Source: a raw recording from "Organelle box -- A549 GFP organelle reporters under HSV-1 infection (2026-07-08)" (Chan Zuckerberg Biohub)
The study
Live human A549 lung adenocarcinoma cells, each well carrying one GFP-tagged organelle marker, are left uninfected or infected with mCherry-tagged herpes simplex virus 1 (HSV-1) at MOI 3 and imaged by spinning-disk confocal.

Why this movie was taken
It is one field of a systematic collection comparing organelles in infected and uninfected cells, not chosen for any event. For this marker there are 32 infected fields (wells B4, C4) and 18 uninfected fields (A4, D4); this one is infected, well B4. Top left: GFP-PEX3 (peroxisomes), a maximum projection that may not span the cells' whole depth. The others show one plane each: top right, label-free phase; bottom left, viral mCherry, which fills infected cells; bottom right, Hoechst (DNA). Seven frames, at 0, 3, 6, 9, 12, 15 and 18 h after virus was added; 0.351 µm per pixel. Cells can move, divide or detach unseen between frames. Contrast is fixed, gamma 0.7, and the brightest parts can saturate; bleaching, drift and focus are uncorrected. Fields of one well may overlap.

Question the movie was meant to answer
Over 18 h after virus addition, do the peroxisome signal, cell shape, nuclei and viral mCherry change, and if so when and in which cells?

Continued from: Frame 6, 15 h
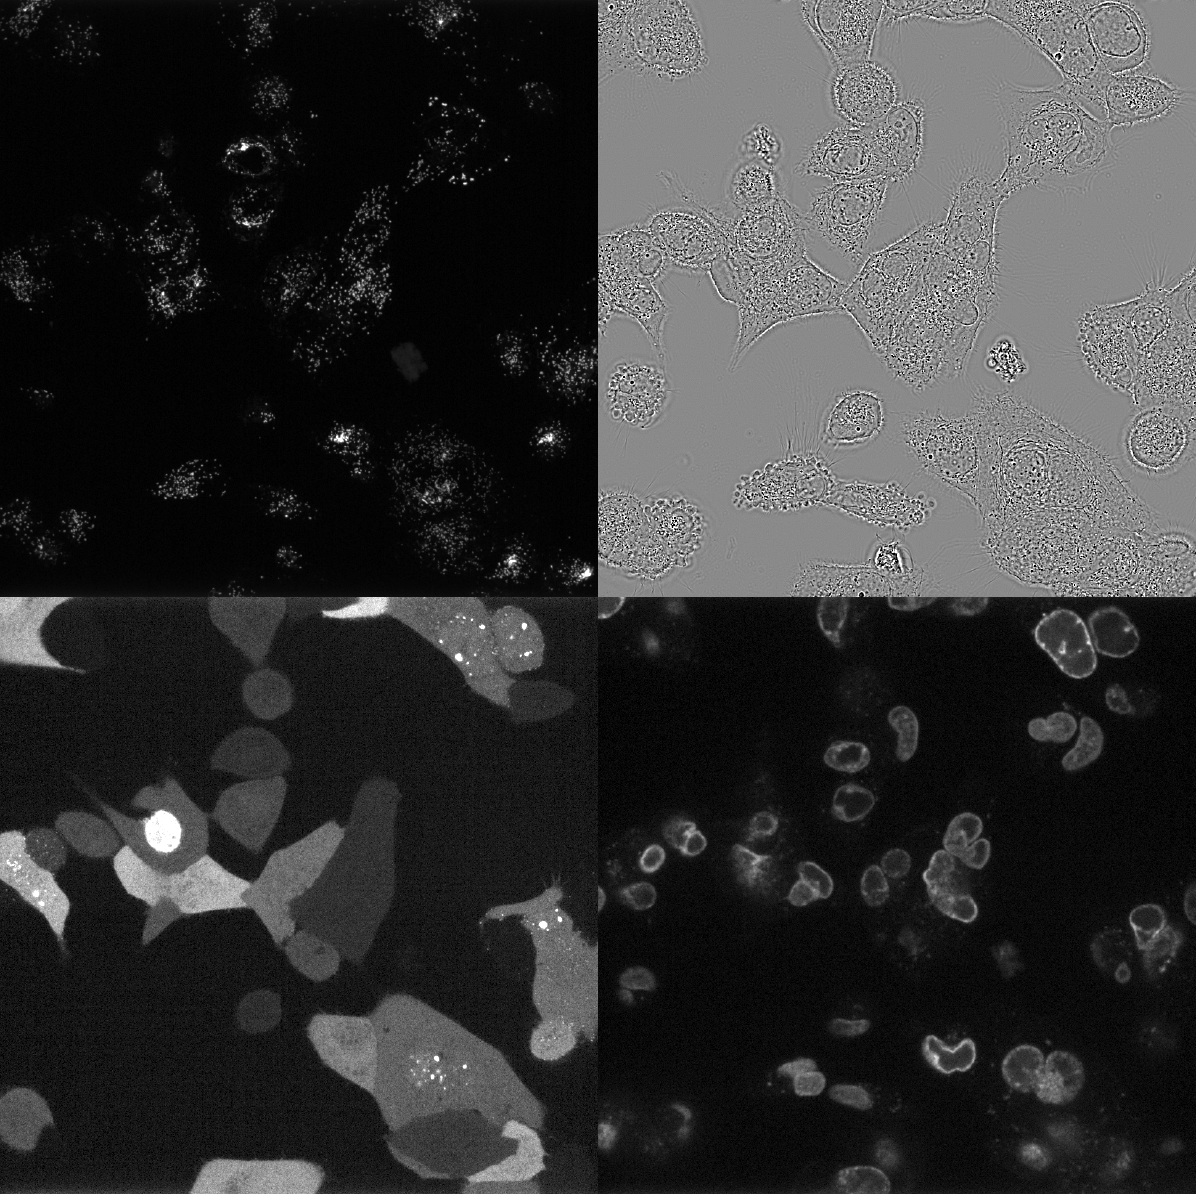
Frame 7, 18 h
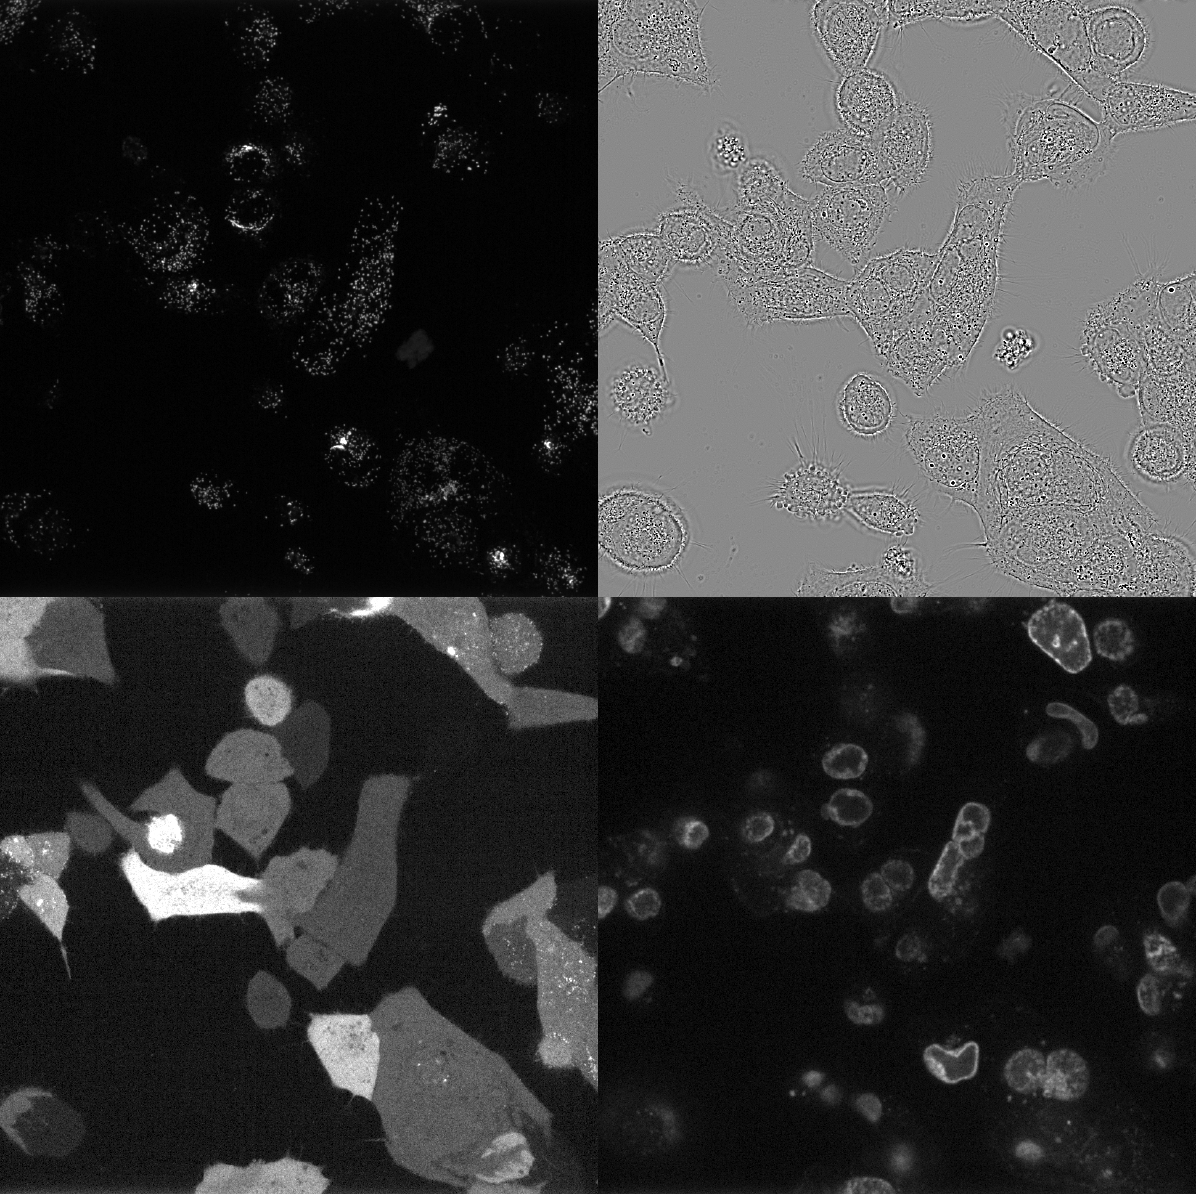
Viral protein is now present in almost every flat cell, and infection continues to deepen. A late cell beside the central column has only now become positive, and one at the layer's edge has risen from a trace. An elongated neighbour of the first infected cell reaches saturation, while that first cell, still over or inside another neighbour, is slightly smaller and ragged.

The mCherry foci over the large cell's nuclei are now fewer and dimmer (about 4, from 18) though its cytoplasm is as bright as before, and other focus-bearing cells show finer specks. Tagged protein may be dispersing or leaving for assembly elsewhere, but one plane cannot exclude a focus shift. DNA-rimmed nuclei persist.

The blebbed mCherry-negative pair has shrunk further, with small, compact nuclei, and is probably dying. Where a positive cell touched a blebbed, nearly negative one at 15 h, there is now one large round body with a bright mCherry crescent around a dimmer interior. The cell with coarse peroxisomes, now with at most a trace of mCherry, has rounded around one oval and one crescent-shaped nucleus. Both may be cells lying within others.

Peroxisomes remain punctate in every arrangement. GFP-PEX3 signal per area of cell is down to about 56% of its start, against 85–102% in uninfected fields, with puncta per area maintained.

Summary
HSV-1 delivers its genome to the nucleus, expresses viral genes and replicates there, so the nucleus and reporter change on the virus's schedule. At 0–3 h these A549 cells were flat and dividing, with no detectable mCherry. At 6 h one rounded cell became faintly positive and another showed a trace, while several cells without visible mCherry had rounded or contracted; uninfected layers stayed flat. By 9 h more cells expressed viral protein, and some nuclei had hollowed out, probably as replication compartments pushed chromatin to the rim. About half the cells were positive at 12 h, most at 15 h and almost every flat cell at 18 h, at very different levels. Delayed first-round expression and spread to neighbours could both explain that staggered course. Some contracted cells respread, some infected cells stayed flat, and a few mCherry-negative cells blebbed or fragmented. Peroxisomes remained punctate, loosening in some infected cells and staying clustered in others, while the GFP-PEX3 signal fell well below that of uninfected layers.

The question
Largely. Viral mCherry is clear: absent at 0 and 3 h, first seen at 6 h, and widespread by 15–18 h. Nuclei change clearly from 9 h, mainly in positive cells but sometimes before the reporter is visible; uninfected nuclei stay textured to 18 h. Cell shape changes from 6 h: cells cover about 84% of this field at 3 h and 57% at 18 h, while three uninfected fields stay or become nearly full. The retraction therefore goes with virus, though in single cells it can reverse and tracks mCherry poorly. Peroxisome arrangement shows no uniform response. GFP-PEX3 signal per area of cell falls to about 56% here, and similarly in two other infected fields, against 85–102% in three uninfected ones, so bleaching alone cannot explain it. Puncta per area hold roughly steady, so the organelles probably carry less marker rather than disappearing. HSV-1 shutoff of host gene expression (PMC7925104) could stop marker renewal, but rounding may also lift peroxisomes beyond the imaged depth, and the large flat infected cell kept most of its signal from 9 to 18 h. Puncta tracked per cell in full z-stacks are needed.

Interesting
1. Two stacked neighbours had peroxisomes around their nuclei at 9 h and mild nuclear cavities at 12 h, when only the lower had a trace of mCherry; both were clearly positive at 15 h and the rings persisted to 18 h. HSV-1 ICP0 dismantles microtubules (PMC2882321), which could reposition peroxisomes, but similar rings occur in uninfected cells, or the cells may simply have contracted. Confidence is low. Image tubulin, a centrosome marker and ICP8 (viral replication protein), with nocodazole.

2. Nuclear mCherry foci in the large cell rose from about 3 at 12 h to 18 at 15 h and fell to 4 at 18 h, while its cytoplasm stayed as bright. They could be capsid assembly sites that later empty, or aggregates of tagged protein, as a badly placed capsid tag can cause (PMC3432071). The dimming is clear, its cause uncertain. Take frequent z-stacks with capsid staining, and block DNA packaging.

3. At 18 h, one round cell holds a crescent-shaped nucleus beside an oval one, and where a positive and a blebbed cell touched at 15 h there is one round body with a bright mCherry crescent around a dimmer interior. The first infected cell also lies over or inside a neighbour. Cell engulfment could clear infected cells or carry virus between them. Confidence is low to moderate, since cells may only overlap or fuse. Test with membrane-labelled 3D imaging and ROCK inhibition.

